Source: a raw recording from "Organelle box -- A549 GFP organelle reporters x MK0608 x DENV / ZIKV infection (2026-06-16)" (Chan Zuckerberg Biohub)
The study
Live A549 human lung adenocarcinoma cells carrying one GFP organelle marker and one mCherry virus reporter are imaged with or without dengue or Zika virus, and with MK-0608 (an inhibitor of viral genome replication) or its solvent DMSO. The collection allows organelles and reporter to be compared across these conditions.

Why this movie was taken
It is one of 9 fields of well B2, uninfected cells with 30 µM MK-0608, a drug-only control. Top left: GFP-TOMM20 (mitochondrial outer membrane), a maximum projection that may not span the whole cell depth. Top right: label-free phase, one plane. Bottom left: mCherry pAL40, a dengue infection sensor; from general knowledge, such sensors are anchored in the endoplasmic reticulum and move to the nucleus when cut by the viral protease. Bottom right: merge, GFP green, mCherry magenta. Spinning-disk confocal; 0.353 µm per pixel; 4 frames at 0, 6, 12 and 18 h after the first frame. Cells can move, divide or detach unseen between frames. Fluorescence is reduced in size, at fixed contrast with gamma 0.7; the brightest parts can saturate. No bleaching, drift or focus correction. Nobody chose this field for what it shows.

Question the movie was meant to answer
In uninfected cells given MK-0608, do the mitochondria, the sensor's distribution and brightness, or the cells' number and shape change over 18 h, and if so how?

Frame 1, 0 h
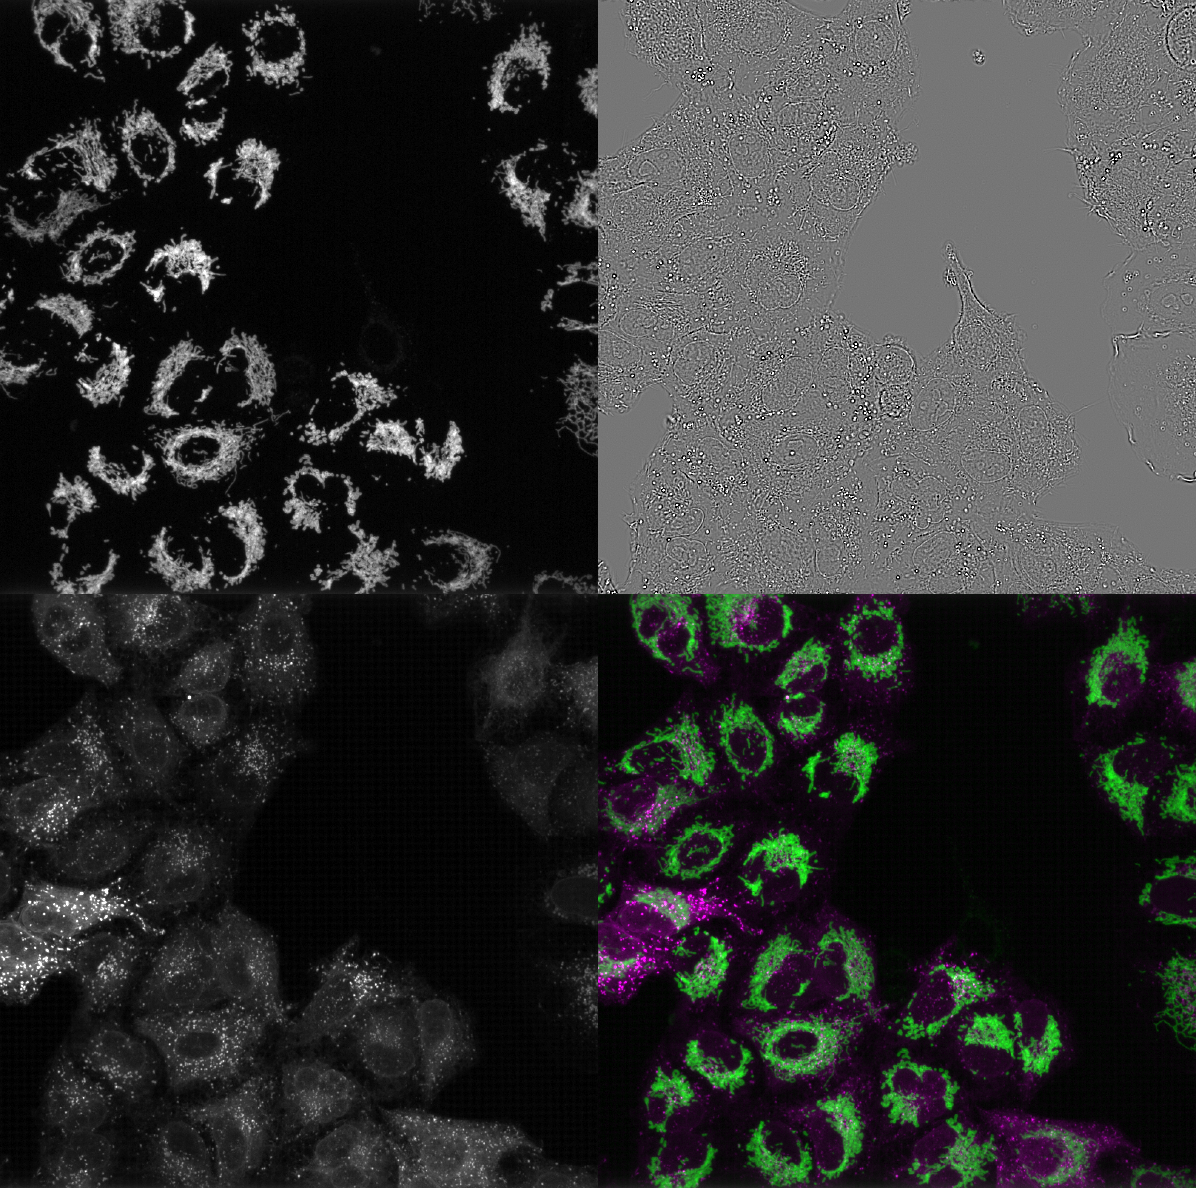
These uninfected A549 cells form a loose epithelial sheet whose free margins border open substrate, about a quarter of the field, and they are being tested for what MK-0608 does without a virus. The drug, 7-deaza-2'-C-methyladenosine, stops viral RNA polymerases once it is converted to its triphosphate (PMC4862633). The closely related 2'-C-methyl-ATP is also a substrate and chain terminator for the mitochondrial RNA polymerase in vitro (PMC3499576), so mitochondria are a reasonable place to look for side effects. TOMM20, part of the outer-membrane import gate, outlines organelles that continually fuse, divide and travel on microtubules.

At this point most cells hold dense mitochondrial networks around or to one side of the nucleus. Many are tubular, with long threads in the flatter cells, while several neighbours carry short, rounded pieces. That mix could be normal variation or an early drug effect; the time since dosing is not given.

The sensor is still mainly cytoplasmic, and most nuclei are no brighter than their surroundings, as expected without viral protease. Its puncta, intense in a few cells on one side of the sheet, are probably overexpressed reporter in aggregates or lysosomes. A tapering cell at the margin has almost no TOMM20 or sensor signal, so it probably expresses little of either construct. Two small, rounded cells pressed together at the nearby sheet edge are just as dim, and their compact shape suggests they have recently divided. Otherwise phase shows spread, attached cells, with no widespread rounding.

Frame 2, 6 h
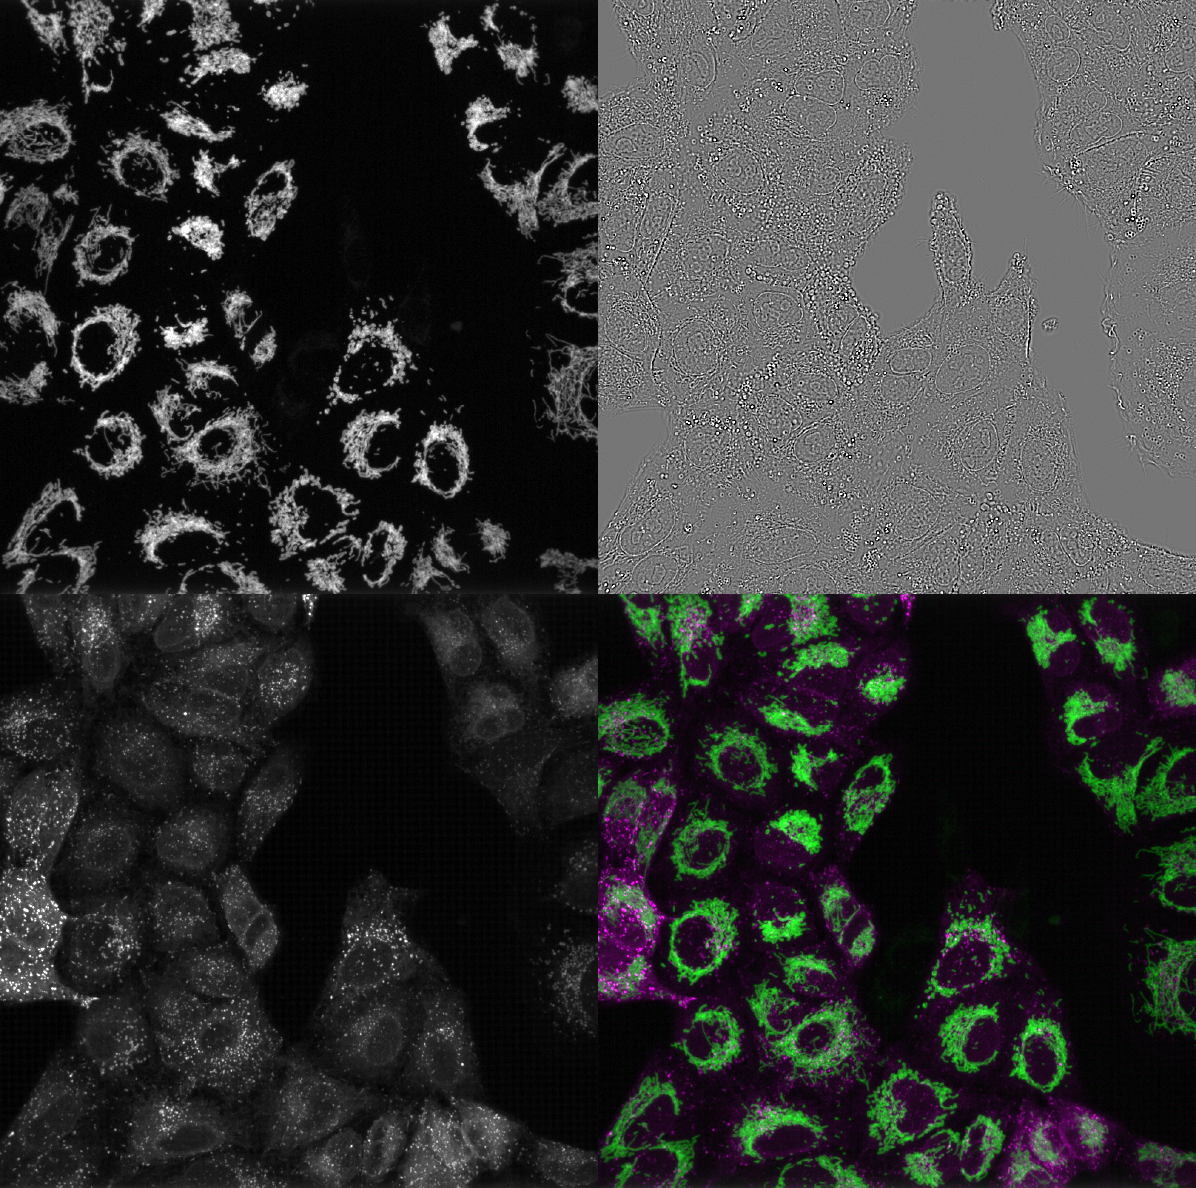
The cells go on moving and probably dividing over these six hours, so MK-0608 has not visibly stopped growth or attachment; the sheet now covers about 85% of the field, up from about three-quarters. The nearly unlabelled marginal cell's territory now holds a slim spindle cell and a pointed neighbour, both very dim for TOMM20. The dim rounded pair nearby has flattened into two adjoining spread cells, as daughters do after division, so four cells now lack most of both signals. Along the lower margin, one sensor-rich, TOMM20-dim cell has given way to two smaller cells with the same look, probably its daughters. Another small abutting pair at the sheet's edge also suggests recent division, although mitosis itself was not caught.

Some edge cells, including that abutting pair and the spindle cell, have gained a fringe of pale, round, micrometre-sized bodies in phase. They could be membrane blebs or swollen vesicles; phase alone cannot say, and the cells remain attached.

Mitochondria still form rings and crescents around nuclei, with long threads in many cells. One marginal cell has rounded, scattered pieces. It is probably the partly fragmented cell seen there at 0 h, because both carry the same coarse cluster of sensor puncta, so this looks like cell-to-cell variation more than a spreading drug effect.

The sensor remains cytoplasmic and punctate, brightest in the same side of the sheet, without general nuclear accumulation.

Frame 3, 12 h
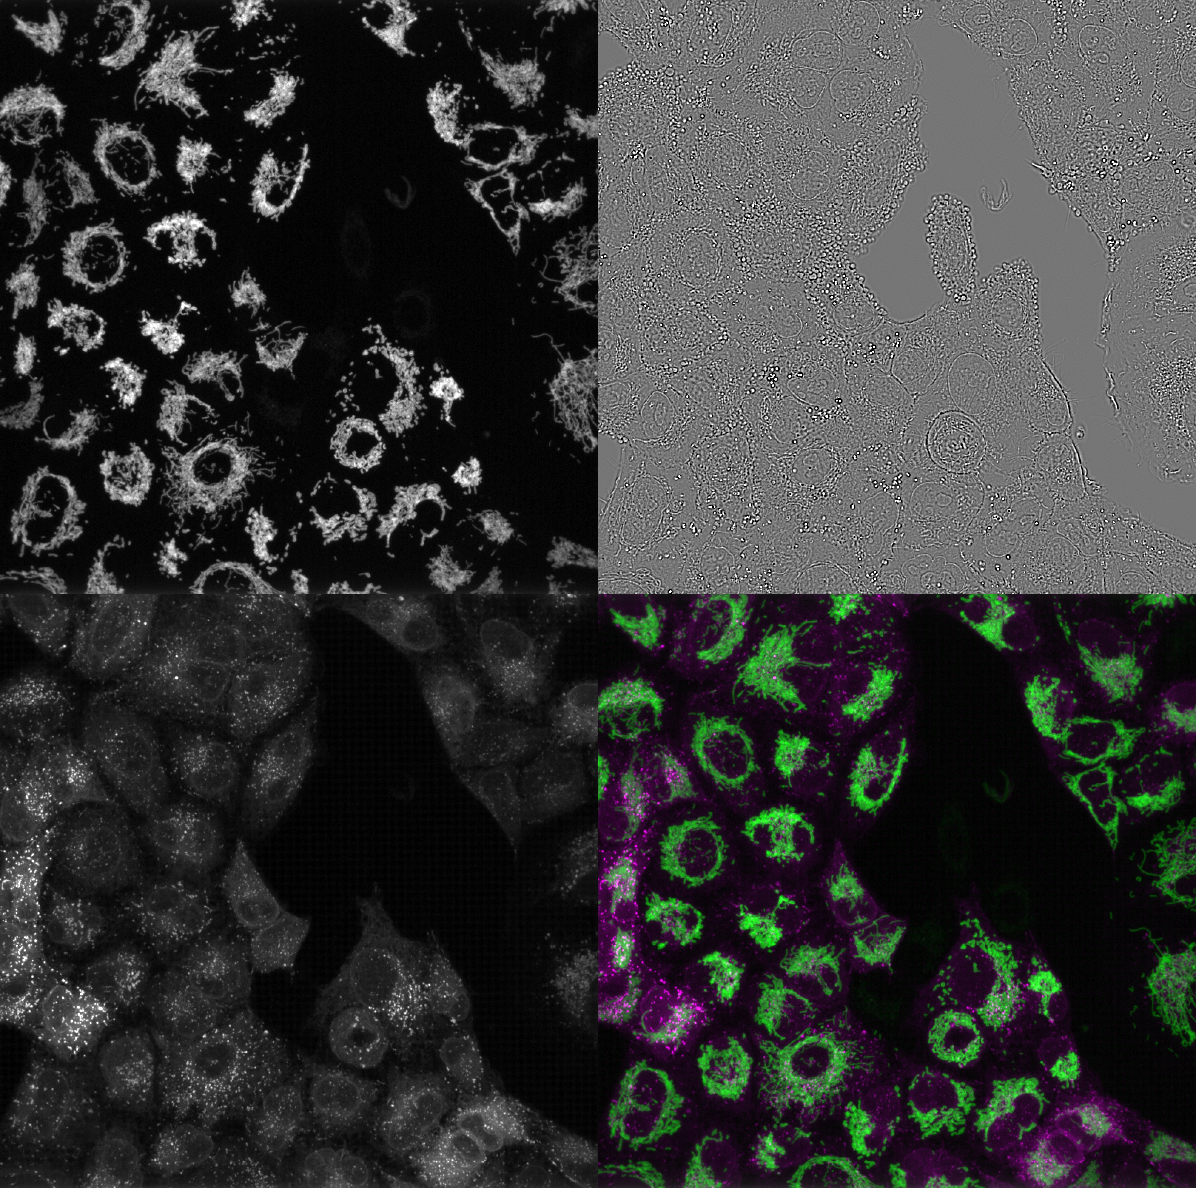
The cells keep dividing and spreading under MK-0608, and this is the best evidence so far that the drug has not stopped the cell cycle. Within the central group, one cell has drawn into a smooth sphere about 20 µm across, with its mitochondria packed in a ring. The sensor is excluded from a compact patch at its centre, where condensed chromosomes would sit. This is probably mitotic rounding, although chromosomes are unlabelled and early detachment would look similar. Beside it, a cell with ring-shaped mitochondria has given way to two small, compact clusters, possibly daughters. The abutting pair at the sheet's edge has spread and its mitochondria have extended threads, which supports the earlier reading of recent division.

The sheet has also nearly filled the open patch at its side and narrowed the main gap, through spreading, migration and added cells; about 90% of the field is covered.

The pale round bodies have become the most obvious change in cell shape. They now line several free margins and completely surround the dim spindle cell, which has lost its thin processes and become a blunt oval. Blebbing or vesicle swelling could do this, but the affected cells stay attached, so it is not yet evidence of death.

The fragmented marginal cell, still marked by its sensor puncta, keeps its rounded mitochondria, and a few neighbours hold short pieces, but most other cells retain tubular networks. The sensor stays cytoplasmic and punctate, with no general move into nuclei; its brightest cells have rearranged.

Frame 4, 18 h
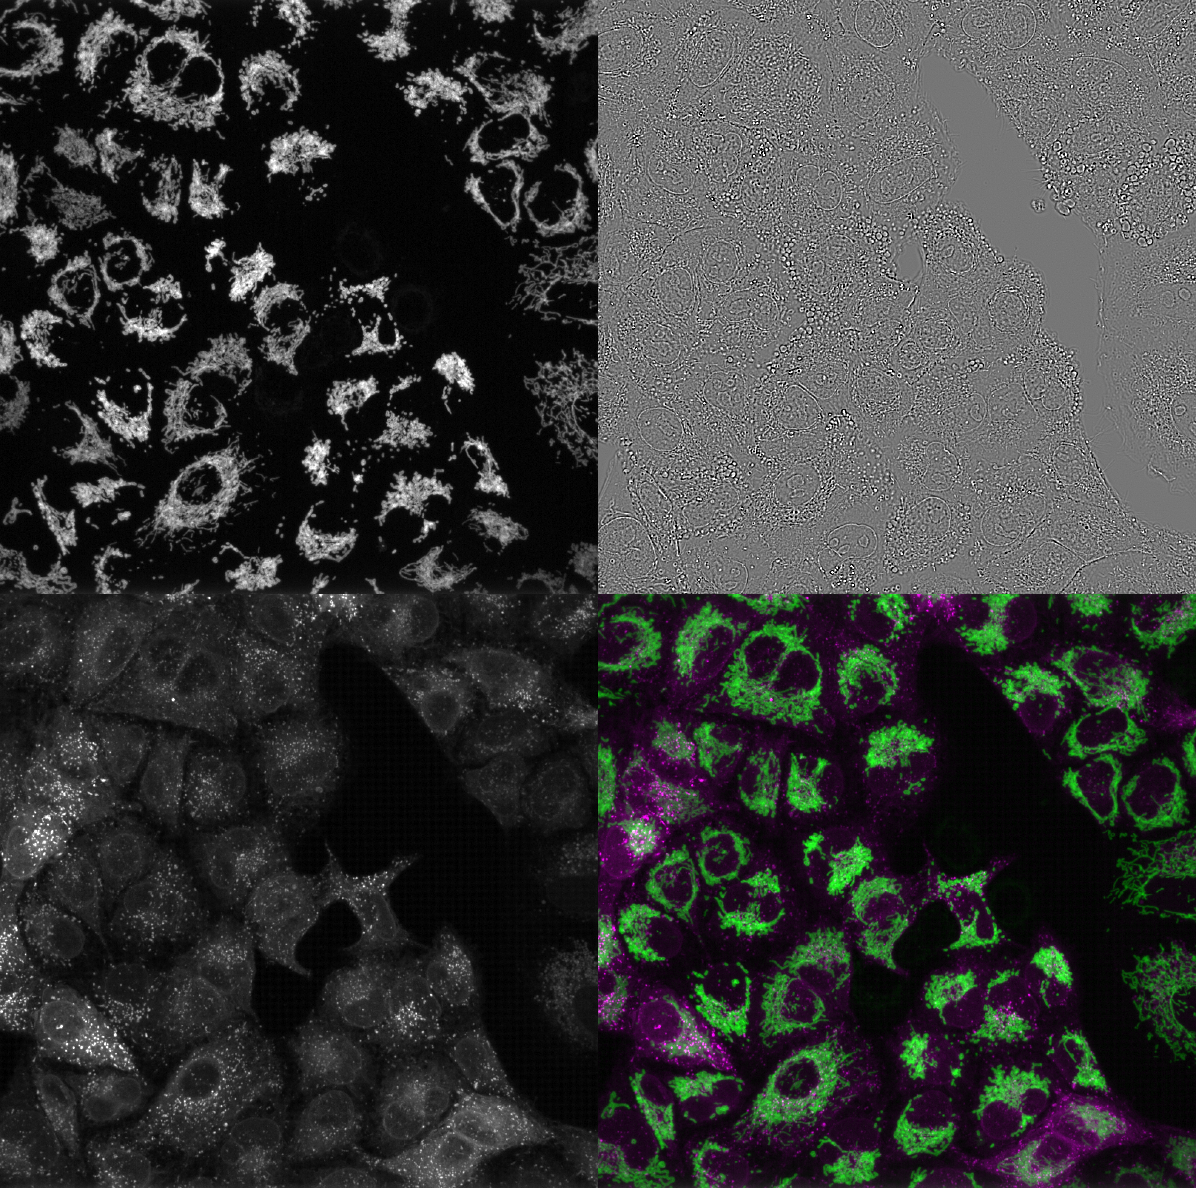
The sheet is still proliferating and closing its gap after another six hours in MK-0608. The smooth sphere is gone, and two neighbouring cells with separate mitochondrial clusters now lie near its site. That favours mitosis over detachment, although the division itself was unseen. Phase shows the open substrate reduced to a narrow strip, about 6% of the field. Four cells almost lacking both TOMM20 and sensor occupy part of the former gap, so regions dark in fluorescence are not necessarily empty.

The fragmented marginal cell can no longer be identified with confidence. An angular cell drawn out between neighbours carries rounded mitochondria, but a cell closer to the old position has scattered pieces too and keeps a coarse cluster of sensor puncta like the one that marked the earlier cell. Elsewhere, tubular networks persist, and flatter cells spread theirs into long threads. Fragmentation has not become general.

The pale round bodies still fringe the dim cells and have become prominent across the gap, while the bead-ringed spindle cell has spread again. Whatever they are, that cell has survived them.

The sensor stays cytoplasmic and punctate without general nuclear gain, while its brightest cells shift. Over 18 h, this field shows no obvious sheet-wide mitochondrial or sensor response; subtle effects would need DMSO comparison and counts.

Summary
Uninfected A549 cells keep a working epithelial sheet in MK-0608. They crawl, spread and probably divide, while microtubule-based transport, fusion and fission reshape their mitochondria. At 0 h, loosely joined cells cover about three-quarters of the field. Most carry tubular TOMM20 networks beside or around the nucleus, and some have short, rounded pieces. By 6 h the margins have reshaped, and small abutting pairs suggest recent division. At 12 h a smooth sphere with a ring of mitochondria and a sensor-free centre is probably a mitotic cell. At 18 h two neighbours near its site fit that reading, though the division itself was not captured. Cells cover about 94% by then, leaving a narrow strip. From 6 h, pale round bodies fringe some free margins, without visible loss of the cells bearing them. Tubular networks persist throughout, with long threads in flat cells. Without viral protease, the sensor should stay tethered, and it does remain mainly cytoplasmic. Its strong puncta, probably aggregates or lysosomal reporter, stay concentrated in a minority of cells.

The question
The movie answers this partly. Mitochondria change shape cell by cell, but all four frames show tubular networks in most cells and no spreading fragmentation. The sensor stays cytoplasmic and punctate, without the nuclear filling that most cells show by 12 to 18 h in a dengue-infected DMSO field. Its mean signal over cell-covered area rises by about 16%, less than in two uninfected DMSO fields (about 35 and 50%), and cell crowding or thickening could explain it. Cells rise from about 40 to nearly 60 by eye, and immigration may contribute. The DMSO fields close their gaps similarly. Shapes change with spreading, probable division and the rounded marginal bodies; there is no widespread rounding or loss. Slower growth, small mitochondrial changes or effects completed before 0 h cannot be excluded from one field without replicate counts and the dosing time.

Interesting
1. Pale round bodies of about 2 µm become denser in phase, by about 50% from 0 to 12 h, and ring some cells completely. Similar fringes already exist at 0 h in an uninfected DMSO field and do not rise in every drug field, so a drug effect is unlikely. They may be blebs, vacuoles or lipid droplets. A membrane dye, a lipid dye and frequent imaging would distinguish these.

2. Four cells nearly lacking both TOMM20 and sensor sit beside the gap from 6 to 18 h. At 0 h there was one tapering cell and a compact, equally dim pair, so the state probably passes to daughters. These cells may have silenced or never received both constructs. Antibody staining for native TOMM20, construct PCR on sorted dim cells and lineage tracking would separate these.

3. At 18 h, one TOMM20 network surrounds two adjacent nucleus-sized clearings, as in a binucleate cell. At 0 and 6 h, however, two separate abutting cells lay close by, with a boundary between them at 6 h, and a sensor line still runs between the clearings at 18 h. Two overlapping sisters are therefore at least as likely as failed cytokinesis; confidence is low. DNA and membrane dyes would test this.

